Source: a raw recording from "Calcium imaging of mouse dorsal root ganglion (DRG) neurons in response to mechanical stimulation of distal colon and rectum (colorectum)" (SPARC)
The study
The authors image DRG still connected to the colorectum ex vivo, to characterise how colorectal sensory neurons respond to mechanical and chemical stimuli and in which ganglia they lie.

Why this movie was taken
It is one of many recordings across ganglia, mice and stimuli, not chosen for its content. It shows the L2 DRG of mouse 20200609 (female, 19.7 weeks, zymosan group; the record does not explain the grouping). VGLUT2 sensory neurons express GCaMP6f (brighter when calcium rises); widefield. The stimulus, read from the file name, is mucosal shear (fluid flow along the colorectal lining); onset times are not recorded. Top: fluorescence as deposited, reduced in size. Bottom: same field after alignment, each spot's rise over its baseline relative to its surroundings (black none, white 4%), lightly smoothed; it hides whole-field changes, and focus shifts, movement or debris can light it up. Rings or crescents there when tissue shifts are probably dust. 175 frames, 0 to 34.8 s; one in 12 of 2100 kept, so brief events can be missed. The record's frame rate and pixel size do not fit this file; scale unknown. Only a small share of the neurons serve the colon.

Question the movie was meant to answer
Do any neurons in this ganglion change calcium during mucosal shear, and if so, where and when?

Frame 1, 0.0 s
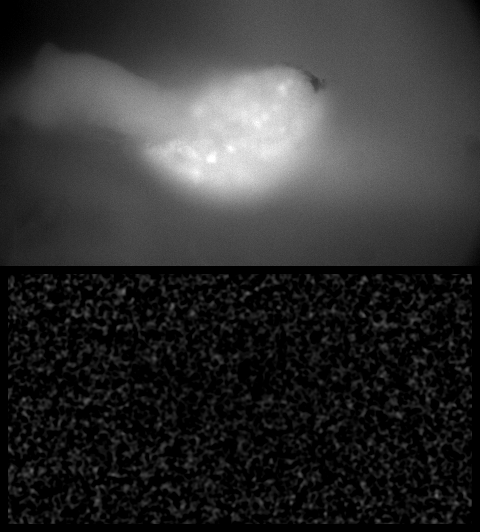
This L2 ganglion holds the cell bodies of sensory neurons whose axons split, one branch running to peripheral tissue and the other into the spinal cord. From other work, colonic afferents at this level travel mainly in the lumbar splanchnic nerves. Flow along the mucosa should deform their endings and open mechanosensitive channels, and if the depolarisation reaches threshold, spikes travel toward the cord. Spikes that also invade the soma open voltage-gated calcium channels there, and GCaMP6f reports the calcium entry as a fast rise with a slower decay. The soma is thus a readout of firing at a distant ending, and because few L2 neurons serve the colon, a response would probably be confined to one or a few cells.

At the start the neurons look quiet. The ganglion glows where VGLUT2 somata are packed, while the attached nerve or root, mostly axons, is dimmer. A few somata stand out, especially near the end where the nerve joins, but steady brightness could mean more indicator, higher resting calcium or better focus, not firing. The change map shows only grain, no soma-sized rise, and is if anything calmer over the ganglion. Whether flow has begun is unknown.

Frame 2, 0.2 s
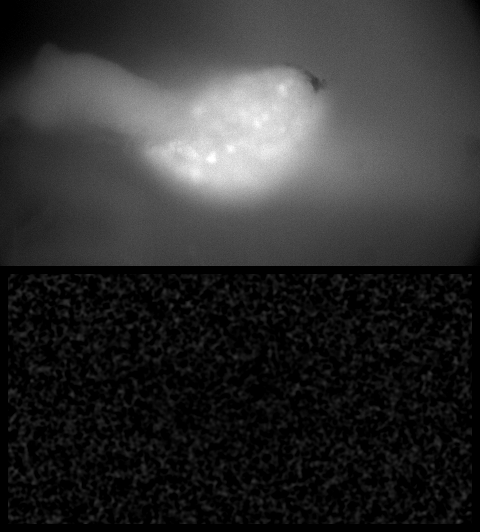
The L2 neurons stay quiet over this fifth of a second: no soma brightens against its neighbours, and the somata that stood out at the start, including the group near the nerve junction, hold the same relative brightness. The change map still carries only fine grain, now fainter across the whole field, bare background included, so the fading reflects noise and not neurons lowering their calcium.

A GCaMP6f signal from a burst of spikes typically climbs within a few hundred milliseconds or less, so a strongly driven soma could already have begun to show in this interval. None does, which probably means that no visible neuron started firing hard. It does not show that colonic endings ignore shear: flow may not have begun, and a single spike, or a cell deep in the ganglion, could be lost in the widefield haze.

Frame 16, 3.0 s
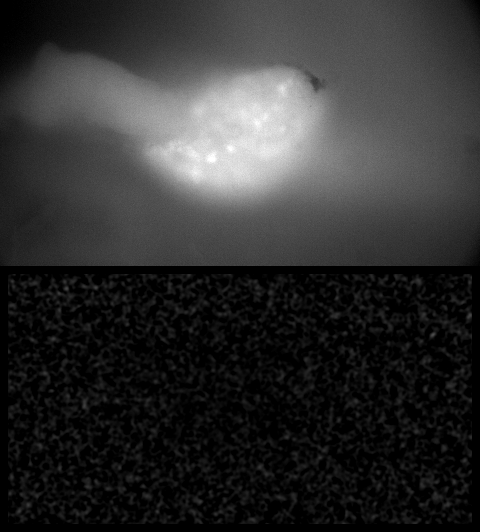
The L2 neurons remain quiet through the first three seconds. No soma-sized rise builds up or persists over the ganglion, and the bright somata near the nerve junction keep their rank against their neighbours. The only slightly brighter speck lies outside the ganglion, where there are no cell bodies, and it has no precursor, so it is probably noise.

This longer wait adds to the earlier notes, because it leaves time for a moderate spike train to summate into a visible calcium rise, and none appears. Silence is the expected resting state: DRG somata receive essentially no synaptic input, and in other work most fire little unless their endings are driven or the cells are sensitised. If zymosan inflamed this colon, any resulting hyperexcitability is not showing as obvious ongoing firing here. Whether the flow has yet to start, or is on but below these afferents' threshold, cannot be told.

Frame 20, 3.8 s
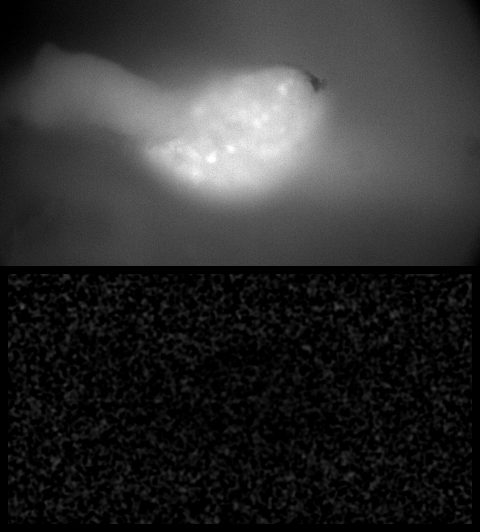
The L2 neurons stay at rest between 3.0 and 3.8 s. No soma-sized calcium rise appears and persists from one frame to the next, and the bright somata near the nerve junction and across the ganglion keep their standing against their neighbours. The speck outside the ganglion at 3.0 s is gone within a fifth of a second, which supports reading it as noise.

The change map's grain is again weakest over the ganglion. This does not mean the neurons are being inhibited: brighter tissue has proportionally less photon noise, so a small rise in a soma should be easier to see here than in the background. Out-of-focus glow from neighbouring cells still dilutes each soma's signal, however, so sparse firing could go unseen. The silence therefore argues against strong or sustained firing in the visible neurons, but does not show whether shear has begun.

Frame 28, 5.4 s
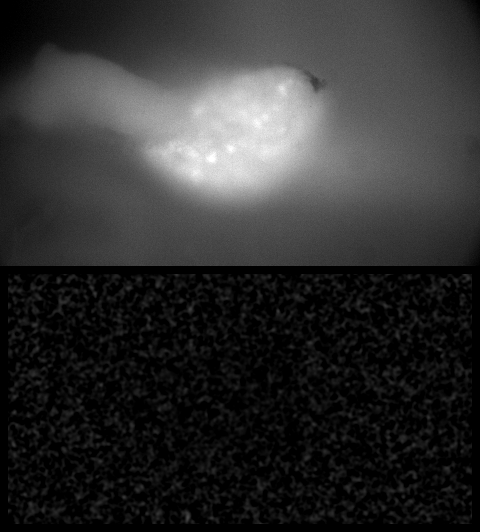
The L2 neurons stay quiet from 3.8 to 5.4 s: no soma-sized calcium rise appears over the ganglion and lasts from one frame to the next, and the change map still carries only shifting grain.

The longer record helps with one question left open at the start. The bright somata near the nerve junction have neither faded nor climbed against their neighbours in over five seconds. GCaMP6f signals from a brief burst usually decay within a second or a few, so these cells were probably not caught at the tail of a discharge. Their brightness more likely reflects indicator level, focus or steady resting calcium, although constant tonic firing could also give a flat signal. If shear is already on, it is not recruiting a visible soma strongly; if it is not, this is simply the resting baseline.

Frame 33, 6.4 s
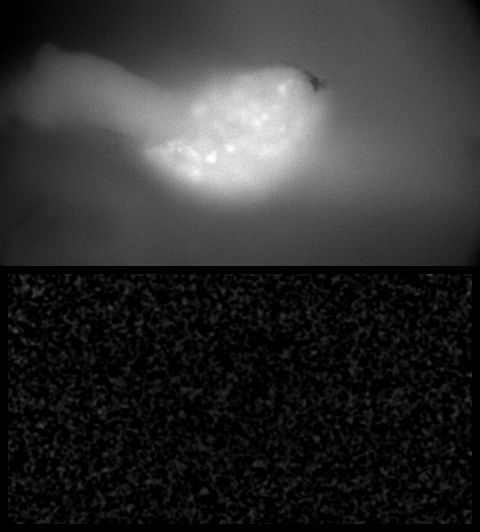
The L2 neurons show no calcium response from 5.4 to 6.4 s, but the tissue they sit in is nudged. At about 5.8 s the ganglion, its nerve, the debris on its edge and the individual somata all shift together by a few percent of a soma's width and stay displaced, while dust and shading fixed to the optics do not move. Something has pulled or pushed the tissue slightly.

The start of flow through the colon could do this, by tugging on the nerve or disturbing the bath, but nothing in the recording dates the stimulus, so this is a guess. No soma brightens against its neighbours, and those near the nerve junction keep their standing. The faint specks in the dim background beyond the far end of the nerve change place from frame to frame and lie where no cell bodies are visible, so they are noise.

The dim nerve also shows no change, but that says little about traffic in its axons: spikes in thin fibres bring in little calcium, and widefield imaging blurs them together. Low-rate firing that reaches the cord while barely loading the soma therefore remains possible.

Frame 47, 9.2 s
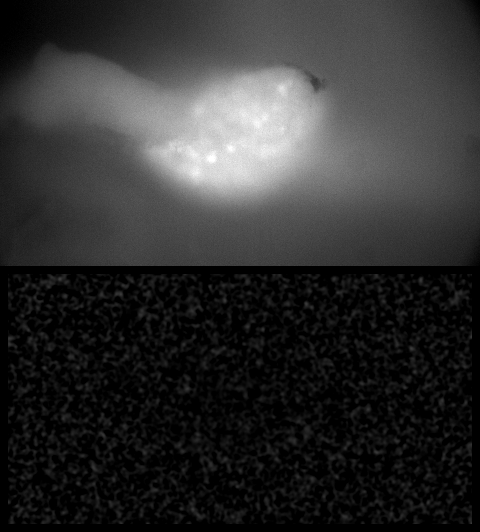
The L2 neurons remain at rest from 6.4 to 9.2 s, while the tissue settles back. The small displacement of ganglion and nerve holds until about 7.6 s and is largely undone by about 8.2 s. No soma develops a calcium rise that holds from one frame to the next, during the displacement or after it, and the bright cells near the nerve junction keep their standing against their neighbours.

In other work, some colonic afferents adapt quickly and fire mainly when a stimulus starts or stops. The kept frames are about 0.2 s apart, and somatic GCaMP6f signals usually outlast that, so a strong onset burst in a visible soma should have left a trace, though one or two spikes could still be missed. If the displacement marked the flow, no neuron resolved here was strongly driven by its start; if it did not, the stimulus may not have begun.

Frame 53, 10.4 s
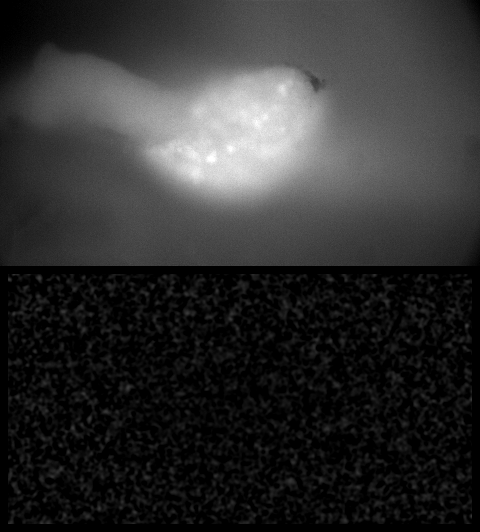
The L2 neurons stay at rest from 9.2 to 10.4 s. No soma gains calcium in a way that builds from one frame to the next, and the bright cells near the nerve junction do not brighten against their neighbours. A faint speck at the nerve's edge close to the ganglion appears only in the last frame and is no stronger than the surrounding grain, so it is not evidence of firing.

Shear may also reach colonic afferents indirectly. In other work, mechanically sensitive enterochromaffin cells in the gut lining release serotonin, which can excite nearby sensory endings, so a response could lag the start of flow. The present silence therefore does not rule out later recruitment, though nothing here shows that this pathway, or the flow itself, is active yet.

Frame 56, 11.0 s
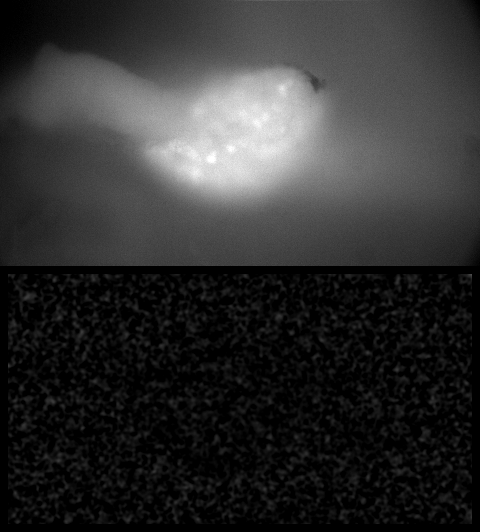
The L2 neurons stay at rest from 10.4 to 11.0 s. No soma gains calcium that holds from one frame to the next, and the bright cells near the nerve junction keep their standing against their neighbours. The faint speck at the nerve's edge sinks back into the grain within about 0.4 s without spreading or strengthening, which supports reading it as noise.

The ganglion also lies still: no rim or crescent of change appears along its edge or around the dark debris there, so tissue movement is probably not masking a response. That stillness does not date the stimulus, because gentle flow over the colonic lining need not tug on the nerve enough to shift the ganglion. Shear may still be absent, or it may be reaching endings whose somata are silent, out of focus or in other ganglia.

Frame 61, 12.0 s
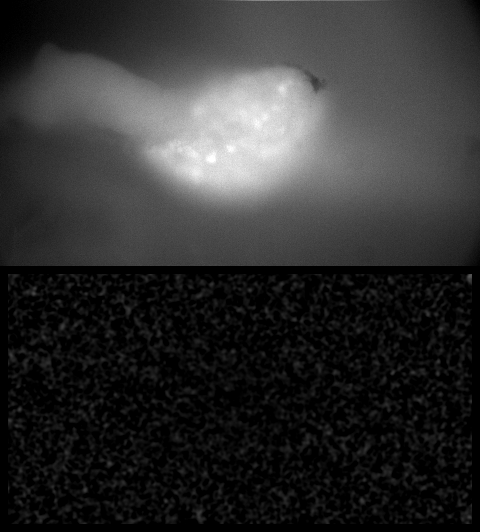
The L2 neurons stay at rest from 11.0 to 12.0 s. No soma gains calcium that holds from one frame to the next, and the bright cells near the nerve junction keep their standing against their neighbours.

The nerve supply of the colon gives one reason to expect little here. In other work in mice, colonic afferents in the splanchnic pathway, which feeds the thoracolumbar ganglia, mostly have endings sensitive to probing in the mesentery or serosa, and few respond to light stroking of the mucosa. Mucosa-sensitive afferents are much more common in the pelvic pathway, with cell bodies in lumbosacral ganglia. Even with flow on, an L2 ganglion might therefore contain very few cells tuned to shear. This is a prior expectation, not something the quiet frames prove, since the flow may still not have started.

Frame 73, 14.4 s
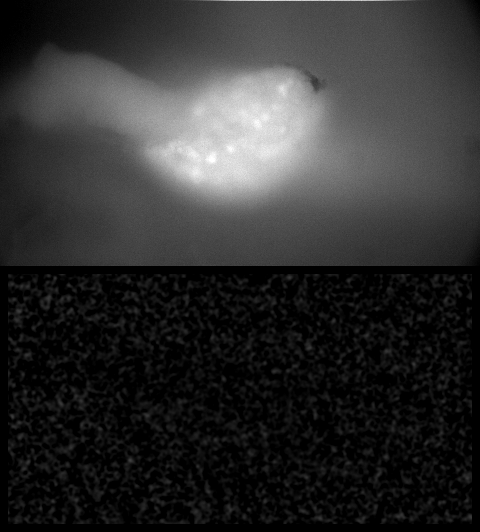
The L2 neurons stay at rest from 12.0 to 14.4 s. No soma gains calcium against its neighbours, but from about 13.6 s the whole field dims: by 14.4 s the ganglion has lost about 0.7% of its light and the empty bath about 2%. A fall shared with cell-free background, and proportionally larger there, cannot be neurons lowering their calcium; a change in lamp, stray light or bath fluid is more likely. The ganglion also begins a slow drift, small compared with a soma.

The quiet also covers groups of cells. In other work on DRG after gut inflammation or obstruction, gap-junction coupling among the satellite glia that wrap each soma increases and neurons become more excitable [PMC4602093], which could let neighbouring neurons activate together. No cluster of adjacent somata rises here, so such coupling, if zymosan induced it, is not producing visible joint activity. This is weak evidence against coupling, because a coupled group still needs one member to fire first. Whether shear has begun remains unknown.

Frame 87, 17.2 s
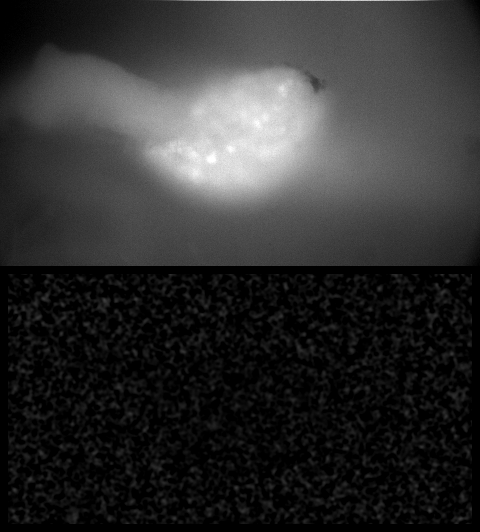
The L2 neurons stay at rest from 14.4 to 17.2 s, about halfway through the recording. The shared dimming reaches its low at about 14.6 s, roughly 1% over the ganglion and 2.5% over the bath, and is gone by about 15.5 s. No soma stands out during the dip or the recovery, so it has no neuronal signature, and it does not show whether flow changed. The bright cells near the nerve junction keep their standing against their neighbours.

Travel time cannot explain this silence. Most colonic afferents are unmyelinated or thinly myelinated, and in other work even C fibres conduct at roughly 0.5 to 1 m/s, so spikes from the colon, probably a few centimetres away, should reach the ganglion within about a tenth of a second. Any longer delay would have to arise at the endings, through slow mechanical or chemical build-up, or from a late start of flow.

Spikes can also pass the axon's branch point toward the cord without fully invading the soma, so a silent cell body is not proof of a silent axon.

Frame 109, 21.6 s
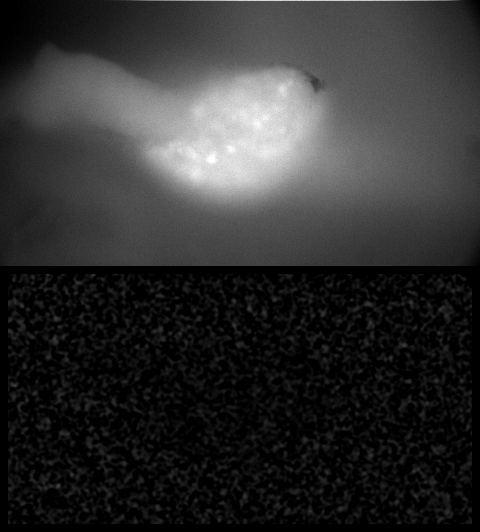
The L2 neurons stay at rest from 17.2 to 21.6 s. No soma gains calcium that holds from one moment to the next, and the bright cells near the nerve junction keep their standing against their neighbours. The patches that flicker over the nerve and background do not recur in the same place, so they are noise.

Zymosan raises another possibility. In other work, a sizeable share of colonic afferents are mechanically insensitive ("silent") in healthy tissue, and some acquire mechanosensitivity after exposure to inflammatory mediators. If this colon was inflamed, such recruited cells could have added responders, but none is visible. This is not strong evidence against sensitisation: the grouping is unexplained, flow may still be off, and shear is probably a weaker stimulus than the stretch or probing usually used to reveal these afferents.

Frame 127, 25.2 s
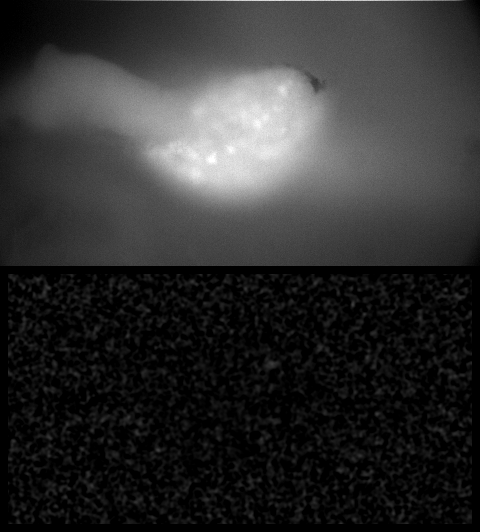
Most L2 neurons stay at rest from 21.6 to 25.2 s, but one spot is gradually gaining signal. In the half of the ganglion away from the nerve junction, toward the debris-marked end, a roughly soma-sized patch creeps up from about 22 s and climbs faster over the last second, reaching about 0.7% above its surroundings by 25.2 s. It sits among the cell bodies, where the grain is weakest, and is broader than that grain, so it is a better candidate than the earlier specks outside the ganglion or on the nerve.

A climb over seconds does not suit one sharp burst. If this is a neuron, low-rate firing that adds calcium faster than pumps remove it would fit better, probably in a cell below the focal plane, since no distinct soma is seen at this spot and the patch has soft edges. A slight focus change is a rival while the ganglion slowly drifts, but the bright somata do not change with it. Even a real rise could be spontaneous firing, because the onset of flow is unknown.

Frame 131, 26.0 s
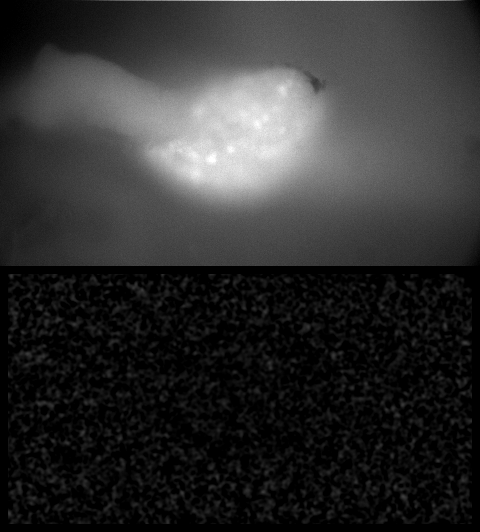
One L2 spot reaches the top of a small calcium-like rise and then eases without returning to rest. The patch in the half of the ganglion toward the debris peaks at about 25.4 s, nearly 0.8% above its surroundings, and has slipped to about 0.5% by 26.0 s, still faintly above the grain.

A rise built over seconds and only partly lost in half a second suits low-rate firing, in which each spike adds calcium before the last has been cleared, better than a single brief discharge. It is small: in this preparation, somatic transients counted as responses rose by 3% within 0.2 s [PMC6513768], although out-of-focus glow could shrink a deep cell's signal. A slight local focus change remains possible, but no paired rims appear and the other bright somata do not change with it.

Neighbouring somata stay quiet, so nothing suggests spread through coupling. Whether shear evoked this or the cell fired spontaneously is unknown.

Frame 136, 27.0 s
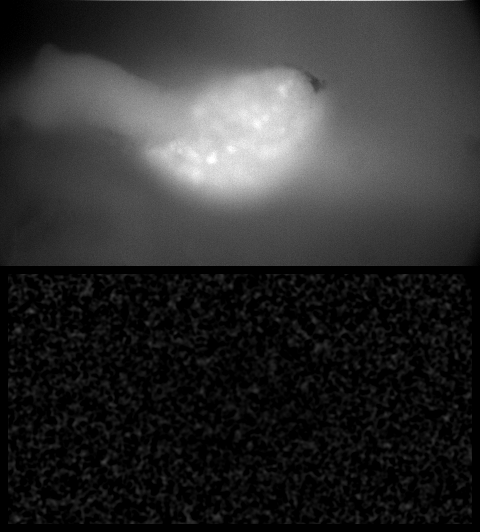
The same L2 spot keeps its small gain from 26.0 to 27.0 s. Measured against its surroundings, it stays about 0.5% above its resting level throughout, so the patch on the change map is one weak, lasting signal that wavers near the noise and not two separate events.

If it is a neuron, its calcium is being topped up about as fast as it is cleared, as low-rate firing would do; a cell that had stopped firing should have lost most of a brief load within a second or a few. Movement is a weaker rival over this second: the debris shifts only in step with the slow drift of the whole ganglion, no sudden tilt shows, and the bright somata keep their standing. A gentle focus change affecting only this place cannot be excluded, and nothing ties the candidate to shear.

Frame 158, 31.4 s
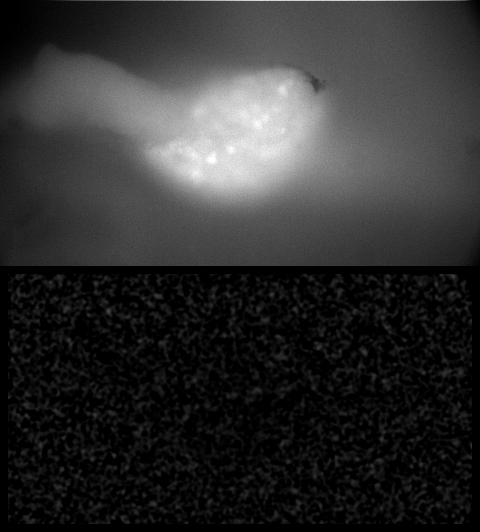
Two spots in the L2 ganglion carry weak, lasting gains from 27.0 to 31.4 s, and no neuron mounts a strong response. The spot toward the debris rises again to about 0.7% at 27.6 s and then subsides unevenly, to roughly 0.3% by 31.4 s. A bright soma nearer the ganglion's centre reaches about 0.8% above its early level at about 29.2 and 30.6 s, without a steep onset.

The first course suits a cell whose low-rate firing is waning, so that clearance overtakes calcium entry. The second is harder to read, because the central soma's level has crept up in step with the slow drift of the ganglion, and a soma brought gradually into better view would do the same without calcium. Other bright somata drift equally and do not brighten, and overall sharpness hardly changes, so a field-wide refocus is unlikely; a local tilt or steadily rising calcium in this one cell both remain possible. Neither spot has a demonstrated link to shear.

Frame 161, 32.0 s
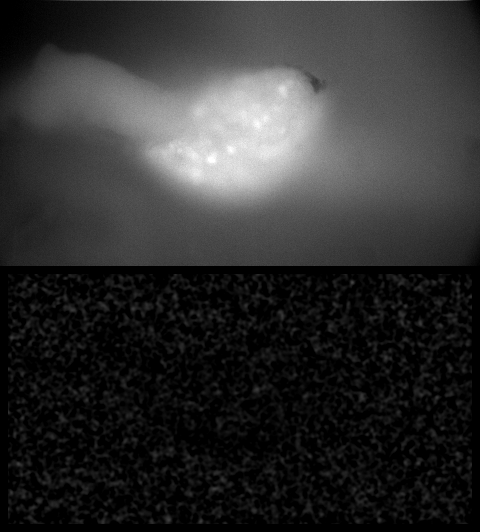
The candidate neuron toward the debris returns to rest from 31.4 to 32.0 s. Its small gain, still about 0.3% at 31.4 s, is gone by 32.0 s, as it would be if firing had stopped and pumps had cleared the last of the calcium. The ganglion does not move back over this time, so the return is hard to explain by displacement; a focus change confined to this spot remains possible.

The bright soma near the ganglion's centre stays about 0.65% above its early level and neither climbs nor decays, showing on the map as a very faint speck. Steady low-rate firing would give such a plateau, but so would the slow drift that its level has followed. The bright cells near the nerve junction keep their standing, and nothing here can be tied to shear.

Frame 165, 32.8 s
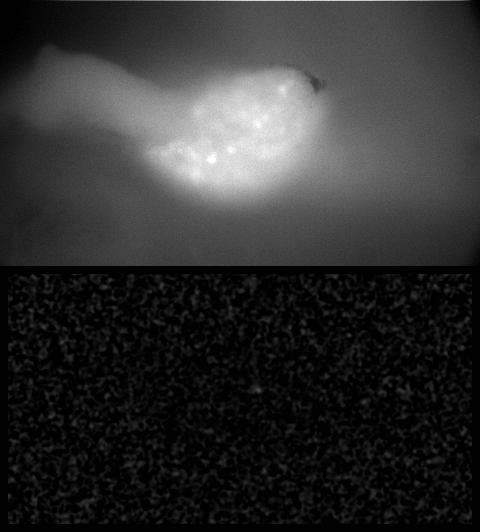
The bright soma near the ganglion's centre may be gaining a little calcium. It steps up from about 0.65% to just over 1% above its early level between 32.0 and 32.6 s, stands clear of the grain on the change map, and is already easing at 32.8 s.

A rise over a few tenths of a second followed at once by decline would suit a few spikes invading the soma, and it is faster than the creep that this soma shares with the drift of the ganglion. It is also a net gain: the light rises over the whole soma with no darker ring around it, as sharpening would leave. The somata near the nerve junction show no matching step, and neither the drift nor overall sharpness jumps, so movement is a weaker explanation for the step than for the creep. The step is only about 0.4%, a few times the noise, so it remains a candidate. Nothing yet links it to shear.

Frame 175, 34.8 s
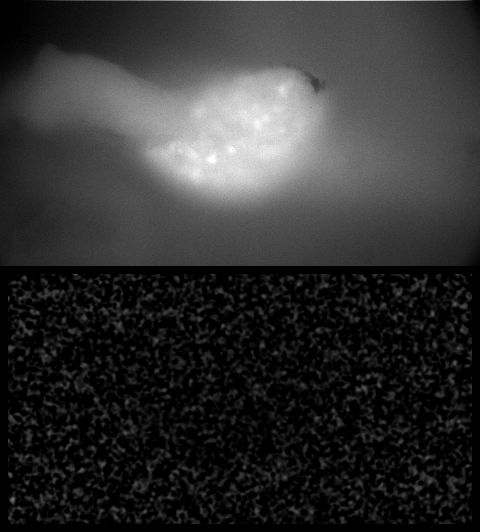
The soma near the ganglion's centre sheds part of its gain but does not return to rest. From its peak it falls to about 0.6% by 33.4 s, rises once more to nearly 0.9% at about 33.8 s, and then stays near 0.7%, with a faint spot still visible at 34.6 s. Two small bumps about a second apart would suit sparse firing, each load partly cleared before the next. The raised level beneath them follows the slow drift of the ganglion, so it is more likely movement than calcium, though steady firing cannot be excluded. Stronger grain across the whole field at 34.8 s hides the spot and says nothing about the cell.

The recording ends with no strong calcium response in any visible L2 neuron. This soma and the earlier spot toward the debris are the only places that rose clearly above the rest of the ganglion, both by about 1% or less, and without an onset time neither can be separated from spontaneous firing. Colonic afferents could still have responded below detection, at another depth or in other ganglia.

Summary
An L2 ganglion holds sensory neuron somata, a few of which serve the colon. Shear should deform endings in the colon and open mechanosensitive channels. If spikes follow and invade the soma, calcium enters through voltage-gated channels and GCaMP6f brightens, then fades as pumps and buffers clear the load.

Up to about 22 s no visible soma showed a discrete calcium rise. The tissue was not wholly still: ganglion and nerve shifted together by a few percent of a soma's width at about 5.8 s and were back by about 8.2 s, and a slow drift from about 12 s reached roughly a tenth of a soma's width. The whole field, bath included, dimmed briefly around 14.6 s. A spot in the half toward the debris then climbed from about 22 s to nearly 0.8% at 25.4 s, stayed raised with a second high at about 27.6 s, and was back to rest by 32.0 s. A bright soma near the ganglion's centre crept up in step with the drift and added a small step, peaking at just over 1% at 32.6 s with a second bump at about 33.8 s; it had not returned to rest at the end. No group of neurons activated together.

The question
The movie answers only partly. No resolved neuron showed a strong calcium response. Two places rose clearly above the rest of the ganglion. The spot toward the debris, about 22–32 s, is the better candidate for a lasting calcium change, because it returned to rest while the drift did not. The central soma's step at 32.6 s is brief and small, and the creep beneath it is probably movement. Both fall short of the 3% rise within 0.2 s counted as a transient in earlier work on this preparation [PMC6513768], though the measurements are not identical.

Without an onset time, neither can be tied to shear. Stronger responses can be seen in this ganglion. In a distension recording of the same field, one soma rose by nearly 2% for several seconds; that soma stayed flat here. In a shear recording at what is probably another depth, two somata responded more strongly than either candidate here. The quiet in this movie therefore does not show that L2 colonic afferents ignore shear; the responders may lie at another depth.

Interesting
1. The spot toward the debris stayed raised for nearly ten seconds, with soft edges and no distinct soma beneath it. This could be low-rate firing in a cell below the focal plane, spontaneous or evoked, or a local focus change. Confidence is low to moderate. All 2100 frames should be checked for spike-like steps, followed by repeated shear with logged onsets at several depths and then nerve block, for example with lidocaine; movement would survive the block.

2. Somata differ persistently in brightness, with a bright cluster near the nerve junction. The difference is clear, but its cause is not: it could be indicator level, neuron subtype, depth, or high resting calcium in stressed cells. Confocal imaging with a calcium-insensitive reference, ionophore calibration and subtype staining would separate these.

3. The tissue jumped at about 5.8 s. Small jumps appear at about 6 s in several companion recordings too, and in the other shear recording of this ganglion one soma's calcium rises at around that time. The jump could therefore mark the start of the stimulus, pulling on the nerve; this is a guess. Filming the colon at the same time, with the pump's timing logged and a run with flow off, would test it. If it is right, neither candidate here responded at the onset of flow.

